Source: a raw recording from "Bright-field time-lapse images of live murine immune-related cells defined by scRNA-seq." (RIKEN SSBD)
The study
The depositors filmed single live mouse cells in bright field (Nikon Ti2-E, 20x objective), then isolated each with an automated cell picker and used single-cell RNA sequencing to assign its type. One set covers three cell lines; the other covers primary peripheral blood mononuclear cells (CD4+ T, CD8+ T and B cells).

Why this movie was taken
It is one of many recordings pairing a cell's live appearance with its sequenced type, and was not chosen for any event. It shows one primary CD4+ T cell, unlabelled; grey levels are optical contrast and depend on focus, not a reporter. There is a single panel and one focal plane, with 30 frames 1 min apart (0 to 29 min). The field is 32 x 32 µm, enlarged 4x from 100 x 100 pixels (0.08 µm per pixel as shown), so fine detail is limited. Contrast is fixed; no frames were dropped or averaged. The crop appears to be re-centred on the cell in each frame (inferred), so travel across the dish cannot be read. No treatment or stimulus is recorded; medium, temperature and substrate are unknown.

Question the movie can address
What do the cell's outline, size and internal contrast look like over 29 min, and do they change?

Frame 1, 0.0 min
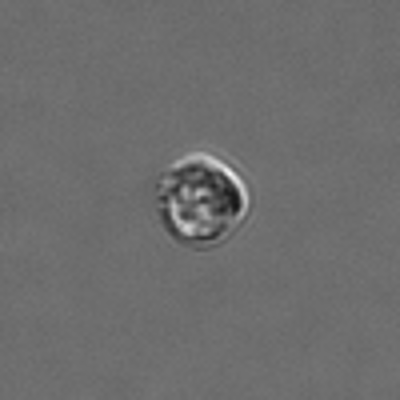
A CD4+ T cell is a small circulating helper lymphocyte. In blood most are quiescent: a nucleus packed with condensed chromatin nearly fills the cell, leaving a thin rim of cytoplasm for the mitochondria and centrosome. Beneath the membrane, an actin cortex tied down by ERM proteins holds the cell round and supports short microvilli. Chemokine or antigen-receptor signals, or contact with an adhesive surface, can remodel that cortex within minutes, giving a leading edge and a trailing uropod. With no recorded stimulus, this movie asks how much an isolated cell reshapes itself over half an hour; travel cannot be judged.

The cell now looks compact and intact, about 7-8 µm across, the size expected of a resting lymphocyte rather than an enlarged blast. Its cortex is not uniformly tense, because the outline bulges into blunt corners on one flank, while the opposite flank carries a small, ragged patch that is probably ruffles or short protrusions. No long uropod or spread lamella is visible, so any polarity is mild. The mottled interior probably combines clumped chromatin with overlying organelles, but unlabelled, focus-dependent contrast cannot separate them. One frame cannot tell whether the corners and ragged patch are active or fixed.

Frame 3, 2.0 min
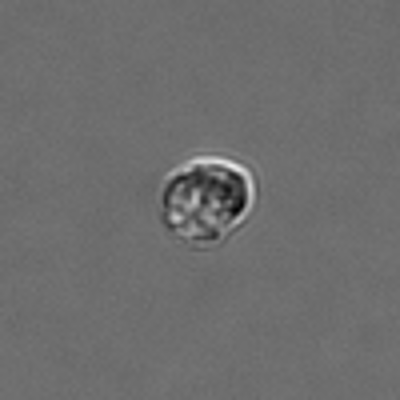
The T cell's cortex is not locked in shape: its outline rearranges within a minute while its overall size stays about the same. By 1 min the ragged patch has gone and the cell is a smooth, slightly elongated oval. By 2 min it is rounder again, with a flattened stretch and a shallow notch on a flank that had been smoothly curved. The corners and ruffle-like patch in the first note were therefore transient, at least as seen in this focal plane. Actin turnover and myosin II contraction can reshape a lymphocyte's cortex this quickly, so local relaxation and tightening is a plausible cause. No side has kept a protrusion, which argues against a stable front and uropod so far.

The interior mottling also changes almost completely between minutes, and turning one view within the image plane does not match it to the next, so simple spinning on the dish is not enough. Chromatin is unlikely to reorganise that fast. The cell may be rolling or tilting out of the plane, shifting in focus, or moving mitochondria and other organelles over its nucleus. If it is loosely attached, rolling could also account for part of the outline change.

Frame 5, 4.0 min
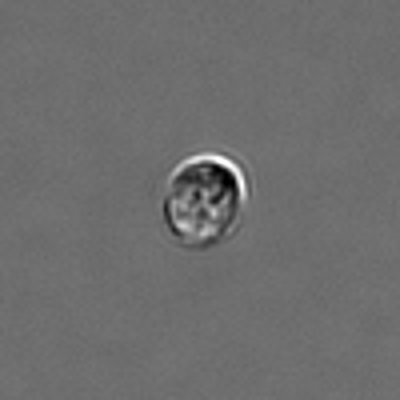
The T cell is still reshaping its surface every minute without committing to a front. By 3 min the flattened flank and notch are gone, and the cell has become a dome on a slightly wider base, with a small shoulder on each side. By 4 min it is a smoother, narrower oval of about 6.5 by 7.5-8 µm, tilted so that its long axis runs obliquely. One shoulder persists as a shallow indentation, while the other has shrunk to a faint rim.

Paired shoulders could mark a weak actomyosin constriction, or a thin cortical lobe that spread and partly withdrew. Migrating lymphocytes are known to form constrictions around the nucleus, but two frames cannot establish that here. Tilting of an uneven cell would give a similar outline, and the mottling has again rearranged too completely to rule this out. The strong edge crescent keeps its orientation as the body changes, so it is probably optical rather than a leading edge. The nearly unchanged projected area gives no sign of swelling or sustained spreading.

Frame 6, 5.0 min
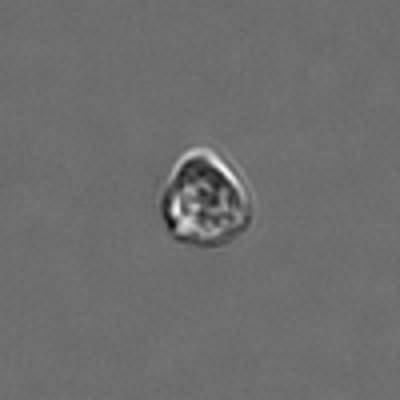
The T cell breaks its oval symmetry and becomes a rounded triangle within one minute, one of its stronger departures from roundness so far. One end narrows to a blunt apex between nearly straight sides, while the opposite end is a broad base with a distinct corner where the outline had been smoothly curved. The cell is now about 7 by 8 µm, so it has redistributed its contents rather than obviously grown. Straight sides meeting at corners suggest uneven cortical tension: actomyosin probably tightens along the flanks while the cortex gives way or actin pushes at the corners. Local adhesion at the corners could do the same.

The shape resembles the dome on a wide base at 3 min, so the cell may be fluctuating around a mild asymmetry, or turning an uneven body in and out of view. The mottling has rearranged again, which keeps rolling possible. The apex could be an early front or tail, but only persistence would show polarity.

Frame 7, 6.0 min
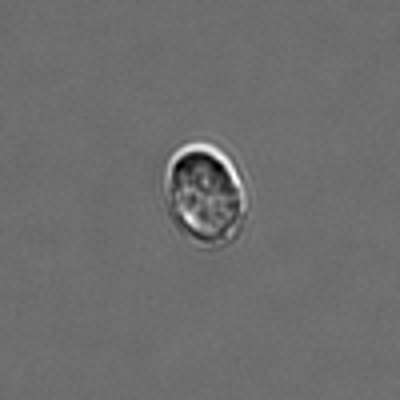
The T cell gives up its triangular shape within a minute and becomes a smooth ellipse about 6 by 8 µm, so the asymmetry at 5 min was not the start of a lasting front or tail. The former apex is now a broad, rounded end, and the wide base has drawn in by about 1 µm and lost its corners. Projected area changes little, which fits redistribution of contents rather than growth, although cell height is unseen. The cortex probably evened out its tension as actomyosin pulled in the base and the corners relaxed. If adhesion had held those corners, it was weak enough to release within a minute. A roll that presents a narrower profile is an equally good explanation, since the mottling has rearranged again.

One small pale lobe remains outside the dark rim near the cell's narrower end, on the same flank as a former corner. It may be a remnant of that corner, a ruffle or a small bleb.

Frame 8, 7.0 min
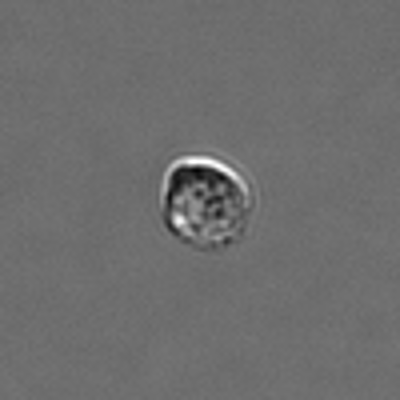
The T cell shortens and widens again, relaxing from its ellipse into a rounder body about 7 by 7.5 µm, so the elongation at 6 min was as brief as the triangle before it. It has not simply returned to a sphere: one shoulder is now a blunt corner beside a flattened, sloping flank. Projected area is again similar, which fits a cortex that keeps redistributing tension around a nearly constant volume.

The more informative change is at the end that carried the pale lobe. There the continuous dark rim has given way to a faint, broken margin dotted with small dark spots, and the lobe is no longer separate. The cell may have spread the lobe into a thin, ruffled edge, which would favour a ruffle over a bleb. This recalls the ragged patch at 0 min, so such edges may recur. However, a tilt that moves this edge out of focus could also break up the rim, and the interior has rearranged again.

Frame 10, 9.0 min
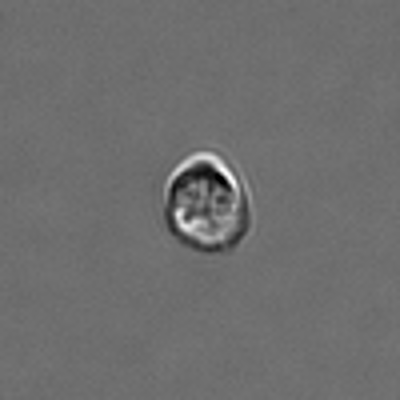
The T cell returns to a dome on a wider base, much like its 3 min shape, then smooths into an egg about 7 by 8 µm. At 8 min its flanks step outward at two shoulders above a flattened base. By 9 min one shoulder has merged into the flank and the base has rounded, while the other flank keeps a double contour, as if a thin lobe or fold of cortex lies along the body. A local actomyosin constriction that relaxes unevenly could produce this, as could a thin lobe drawing back on one side.

The blunt apex persists through both frames, hinting at a recurring mild axis, though no uropod or sustained spreading appears. The ragged margin of 7 min is replaced by a continuous dark rim within a minute, so it was a brief ruffle or a tilt out of focus. The interior pattern changes again, so rolling of an uneven cell remains possible.

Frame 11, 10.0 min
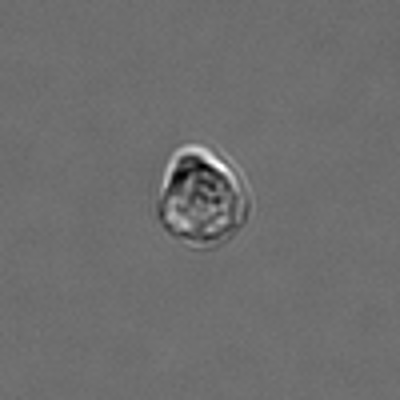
The T cell pushes its blunt apex off to one side and keeps a thin lobe along the opposite flank, so its mild asymmetry has sharpened rather than evened out. The flank carrying the lobe now slopes nearly straight from the leaning apex, and the double contour seen at 9 min resolves into a strip about 1 µm wide that ends in a small corner near the base. Its persistence favours a real cortical fold or thin lobe over a one-frame tilt. The cell is still about 7 by 7.5 µm, so nothing suggests growth.

A dark band now sets the apex apart from a rounded interior. This may be a cap of cytoplasm beside the nucleus, displaced by contraction along the flanks, but no marker confirms the nucleus. The base rim has thinned and gained a pale fringe, so a focus change probably sharpens some of this detail. A narrow apex has now lasted three frames, the longest so far, but no uropod has formed.

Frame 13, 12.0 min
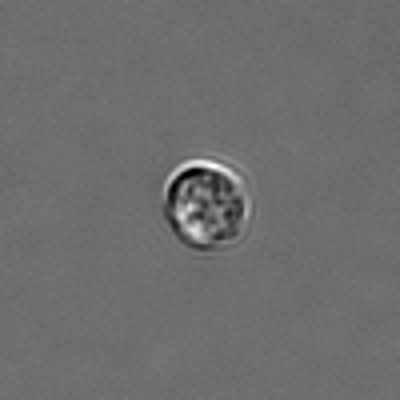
The T cell loses the asymmetry it had built up and rounds into a nearly circular body about 6.5 by 7 µm, its most regular shape for several minutes. This happened in two steps. By 11 min the thin lobe had merged into its flank and the cell had lengthened to about 8 µm, with a broader, angular apex and a faint, uneven margin at the opposite end. By 12 min the apex and corners were gone. The narrowed end therefore lasted about four frames, then collapsed within a minute, which argues against an established uropod.

A cortex regaining even tension would pull in the lobe and apex this way, probably through actomyosin contraction. The slightly smaller outline suggests a taller cell rather than lost volume, but rolling to an end-on view would look similar. The dark band I read as a possible cytoplasmic cap now follows the smooth rim as a crescent, so it was probably largely edge shading.

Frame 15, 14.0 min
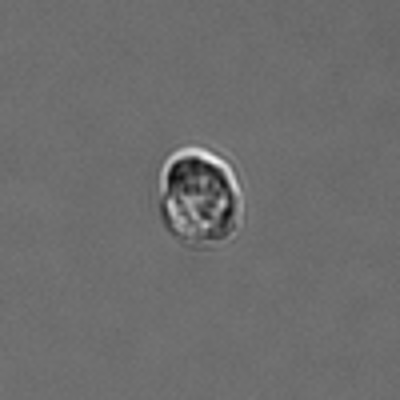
The T cell's rounding lasts only about a minute before its cortex becomes uneven again. By 13 min one flank carries a small, pointed corner, and from there a faint, thin margin runs along the neighbouring edge. This looks like a short ruffle or fold, perhaps a brief actin-driven protrusion. By 14 min the point is gone and the cell has lengthened to about 6.5 by 8 µm, with a domed end, an angular shoulder on one flank and a shallow indentation on the other. A small, grainy lobe remains at the wider end, possibly what is left of the fold.

The indentation and shoulder could mark weak actomyosin tightening around the middle, pushing contents toward the ends, but they are not clearly a matched ring. The return of a dome-and-base form, seen at 3 and 8 min, favours repeated fluctuation around a mild asymmetry over steady rounding. Rolling of an uneven cell remains possible, since the interior pattern rearranges again.

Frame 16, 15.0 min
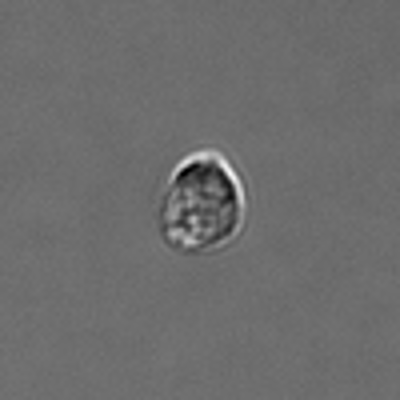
The T cell narrows its domed end into a blunt apex and shifts its bulk toward one side of the base, becoming a lopsided teardrop within a minute. It still measures about 6.5 by 8 µm, so this again looks like redistribution rather than growth. The flanks beside the apex have straightened, and the shallow indentation has filled out into a fuller, faint-edged flank. The grainy lobe at the base is gone, and that side now tapers smoothly while the opposite corner is fuller.

One explanation is that actomyosin tightened around the narrow end and pushed contents toward a more relaxed cortex at the base. The indentation's loss after one frame weakens my suggestion of a contractile waist at 14 min, unless it was very brief. The apex resembles those at 5 and 10 min, supporting a recurring asymmetry, but not yet a uropod. The rearranged interior means a roll that turned the pointed side into view remains equally plausible.

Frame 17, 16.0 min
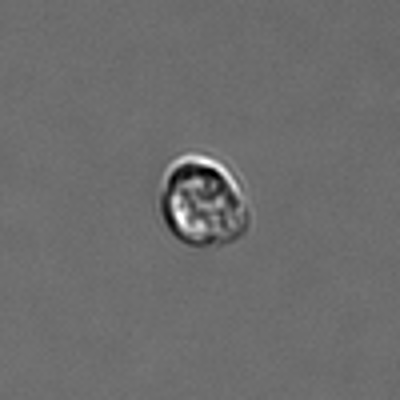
The T cell gives up its teardrop shape and separates into a rounded main body with a thinner side lobe. The blunt apex has broadened into a dome and the cell has shortened from about 8 to 7.5 µm, so this narrowed end lasted barely a minute, again too brief for a uropod. The lobe, roughly 2 µm wide, sits at one corner of the base. A sharp notch marks its junction with the body, whose thick dark rim stops there and gives way to a fainter margin.

The lobe could be a thin actin-driven protrusion, or a bleb where pressure pushed membrane through a weak cortex. Its grainy interior and incomplete neck do not settle this; regrowth or retraction over the next frames might help. Contrast is stronger throughout, so a focus shift or roll may have revealed a lobe already present. The ring-like feature beneath the dome could be an organelle or chromatin, but cannot be identified.

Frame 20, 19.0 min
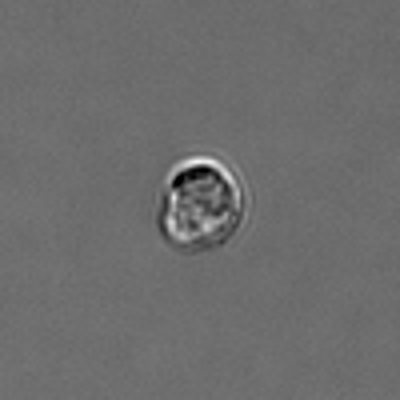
The T cell absorbs its side lobe and then passes through another cycle of rounding, cornering and partial relaxation, still without settling on a front. By 17 min the notch is gone and the body is nearly round, about 7 µm across, with a broader, faint margin along the flank that carried the lobe. A thin cortical sheet spreading along the body fits this somewhat better than a discrete bleb, but a roll could also merge the two outlines.

By 18 min the cell is a rounded triangle about 7 by 8 µm, with a blunt corner on that flank and a ragged edge at the base. Within another minute the corner draws in, leaving a dome with a shallow indentation on the opposite flank and a thin, speckled margin around the base. Uneven actomyosin tension could drive this sequence. The triangle echoes 5 min and the speckled edge echoes 7 min, supporting recurrent shape fluctuation, although the rearranged interior keeps rolling possible.

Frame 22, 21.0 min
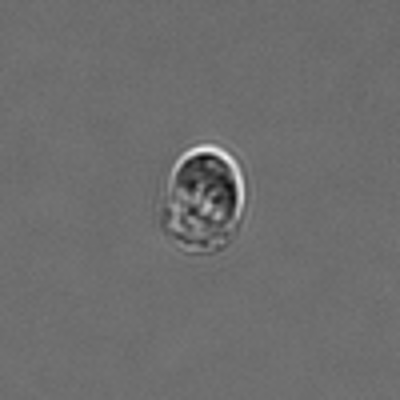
The T cell stretches along its dome-to-base axis and opens a thin, uneven lobe at the base, its longest shape so far. At 20 min it is still compact, about 7 by 7.5 µm, with paired shoulders below the dome and a continuous dark rim replacing the speckled margin. A minute later it measures about 6 by 8.5-9 µm, the shoulders have mostly smoothed away, and a broken dark line separates the body from a grainy outer margin 1-1.5 µm wide.

The flanks have drawn in as the base extended, leaving projected area almost unchanged, so the cell has probably deformed. Actomyosin may be squeezing contents toward a softer cortex there, or actin may be pushing out a ruffled sheet. The faint, irregular margin fits a ruffle better than a smooth bleb. Ragged edges keep returning to the basal half, but this is also where directional shading makes the outline faintest, and their exact place has varied, so they are weak evidence for a cell axis. A tilt onto the cell's long side could contribute, and persistence is needed to call this a front.

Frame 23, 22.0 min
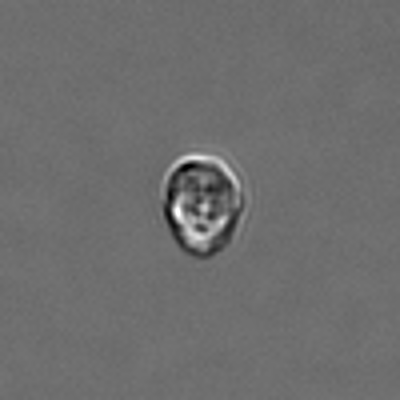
The T cell draws its ragged basal lobe into a smooth, tapered end, so the lobe open at 21 min did not go on to spread as a front. The base now narrows to a blunt tip between nearly straight flanks, while the dome has broadened and flattened, with a corner on one shoulder. The cell is slightly shorter and wider, about 6.5 by 8-8.5 µm, which again fits redistribution of contents. Actomyosin tightening around the base could gather in a thin lobe and push contents toward the dome, although a roll or focus shift could also replace the broken margin with this continuous dark rim.

A pale, curved band now separates a rounded, mottled interior from the tip. This is perhaps the nucleus with cytoplasm gathered behind it, as in a polarised lymphocyte, but no marker confirms that. The long axis has lasted two frames, yet the narrow end now lies opposite the earlier apices, weakening my case for a fixed polarity.

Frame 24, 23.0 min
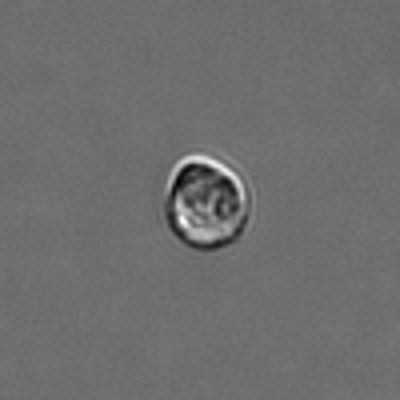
The T cell pulls in its tapered base and becomes a rounded, slightly lopsided egg, ending the elongation of the previous two frames. It shortens from about 8-8.5 to 7.5 µm while staying about 6.5 µm wide. The base is now broad with a smooth, continuous rim, and the flattened dome has become an off-centre blunt apex with one nearly straight, sloping flank, much as at 10 min. The narrow end has therefore switched sides within a minute, which argues against a maintained front and uropod.

Actomyosin could have drawn in the tip and pushed contents back toward the dome. The smaller outline without added width would then require a taller cell, and a roll toward an end-on view would look the same. The pale band I read as a possible boundary between nucleus and cytoplasm is gone, which weakens that reading. A small ring-like feature now lies near one flank, but it cannot be identified or matched to the one at 16 min.

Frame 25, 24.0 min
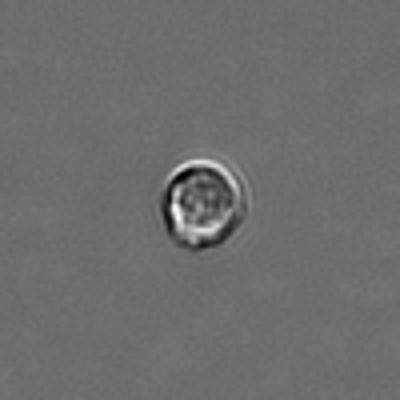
The T cell loses its off-centre apex within a minute and rounds up at the dome, while its cortex becomes uneven around the base instead. It is now about 7 by 7.5 µm, so size has barely changed. The sloping flank has filled out into a smooth arc, but below it a faint margin about 1 µm wide ends in a blunt corner, and a small pale gap interrupts the basal rim. Tension probably evened out over the dome while a low ruffle or fold formed around the base. Uneven edges have recurred in this half of the cell, but its outline is also the faintest under the directional shading, so this adds little to the case for a fixed axis.

The interior now appears as a rounded, mottled disc about 4.5-5 µm across, set toward the dome. It could be the nucleus with its clumped chromatin, leaving more cytoplasm basally, but a roll or focus shift could also produce this view. The ring-like feature is no longer recognisable, so it gives no landmark for testing rotation.

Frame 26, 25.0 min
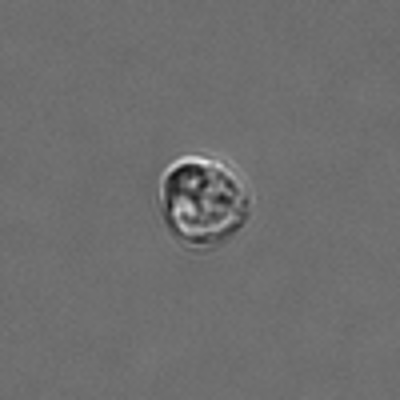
The T cell keeps its unevenness on one flank and smooths the rest of its base. The blunt corner seen at 24 min persists, but its faint margin has become a short, broken edge with a small dark spot and a slight notch. A nearly straight flank now slopes down to it from the dome, whose crown has shifted to the opposite side. The small basal gap has closed into a continuous rim. A ruffle or fold gathering at the corner would fit, with actomyosin perhaps flattening the adjoining flank, but two frames do not make a front. The cell remains about 7-7.5 µm across, with no sign of growth or spreading.

The rounded disc has given way to coarse dark and pale patches reaching close to the edge, which weakens my reading of it as the nucleus. Organelles may have come into view over the chromatin through a roll, or a focus shift, since the rim has also thinned. Chromatin rearrangement within a minute is less likely.

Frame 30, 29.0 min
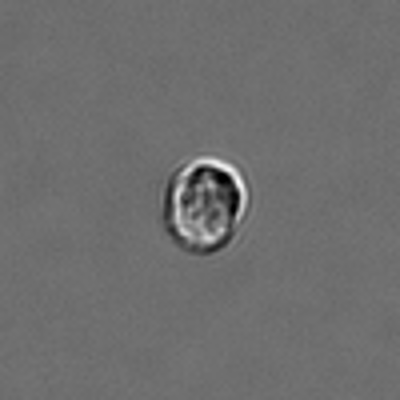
The T cell rounds up by absorbing its uneven flank, then elongates again within the last minute. At 26 min the corner and broken edge have become a smooth lobe about 1 µm wide along that flank. By 27 min it is only a faint, speckled margin, and at 28 min the cell is nearly circular, about 7 µm across. This side feature lasted three or four frames, outliving most protrusions here, and its merging into the body fits a thin cortical fold drawn in as tension evened out. At 29 min the cell is an oval of about 6.5 by 8 µm with a slight indentation on that flank. Along the opposite flank a dark band about 1 µm wide steps out below the dome and runs to the base, perhaps another low fold, although shading could exaggerate it.

Over 29 min the cell repeatedly and reversibly changed shape without net growth, sustained spreading or a stable front and uropod. Its projected area varied by only about 3-4%, and longer views tended to be narrower, as expected if a body of steady volume is being deformed; a rigid body merely rolling would vary more in area. Cortical activity is therefore the likelier source of much of the outline change. The interior pattern differs almost as much after one minute as after ten, so organelle movement, rolling and focus cannot be separated there. The cell stayed intact, but its activation state cannot be read from shape alone.

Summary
A CD4+ T cell holds its shape with a thin actin cortex around a nucleus that, in resting cells, is known to fill most of the volume. Local changes in actin assembly or myosin contraction can therefore reshape it within a minute. This cell stayed intact and compact, mostly 6-7 by 7-8.5 µm, but its outline kept changing. It had blunt corners and a ragged patch at 0 min, a rounded triangle at 5, an ellipse at 6 and a broken margin at 7. A narrowed apex lasted about four frames to 11 min, then the cell was nearly round at 12. A dome-and-base form appeared at 3, 8, 14 and 20 min. A side lobe came and went at 16-17 min. The cell reached its greatest length, about 8.5-9 µm, at 21 min, tapered at 22 and shortened at 23. It was nearly circular at 28 min and oval at 29. Longer views tended to be narrower at almost constant projected area, so uneven cortical tension probably drove much of this, with rolling a possible contributor.

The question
The movie largely answers this for outline and projected size. The outline clearly changes: compare the cornered cell at 0 min, the dome with an indentation at 14, the tapered form at 22 and the oval with one indented flank at 29. These changes reverse, and no front or uropod persists. Projected area varies by only about 3-4% with no clear trend; the 21 min elongation came with narrowing, but cell height and volume are unseen. Internal contrast also changes from minute to minute, from scattered dark spots at 7 min to a mottled interior bounded by a pale band at 22. What those patterns represent is not answered, because out-of-plane rolling, focus and organelle movement cannot be separated in one unlabelled plane.

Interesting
1. Length and width tend to change in opposite directions while projected area stays nearly fixed, which favours a cortex deforming a steady volume over a rigid cell that merely rolls; confidence is moderate. Thin, ragged margins recur in the basal half (7, 18, 19 and 21 min), but the outline is faintest there under the directional shading, and other ragged edges lay on flanks (0, 13, 25 and 27 min), so confidence in a fixed ruffling site is low. Imaging F-actin and myosin II every few seconds, with and without Arp2/3 or myosin inhibitors, would test both.

2. The interior rearranges almost completely between frames, faster than chromatin is likely to, and no turn within the image plane restores the match. Another CD4+ T cell in the dataset does the same while staying nearly circular, so interior change need not accompany shape change. Out-of-plane rolling, organelle traffic and focus all remain possible; confidence that rolling dominates is low. Fast three-dimensional imaging with nuclear, mitochondrial and membrane dyes, on adhesive and non-adhesive surfaces, would separate them.

3. At 22 min a pale band separates a mottled interior from the narrow tip, and at 24 min a rounded disc sits toward the dome. The nucleus may briefly shift off-centre as the cortex contracts. Confidence is low, since neither view lasted. Live nuclear and centrosome labels would show whether displacement precedes or follows each shape change.

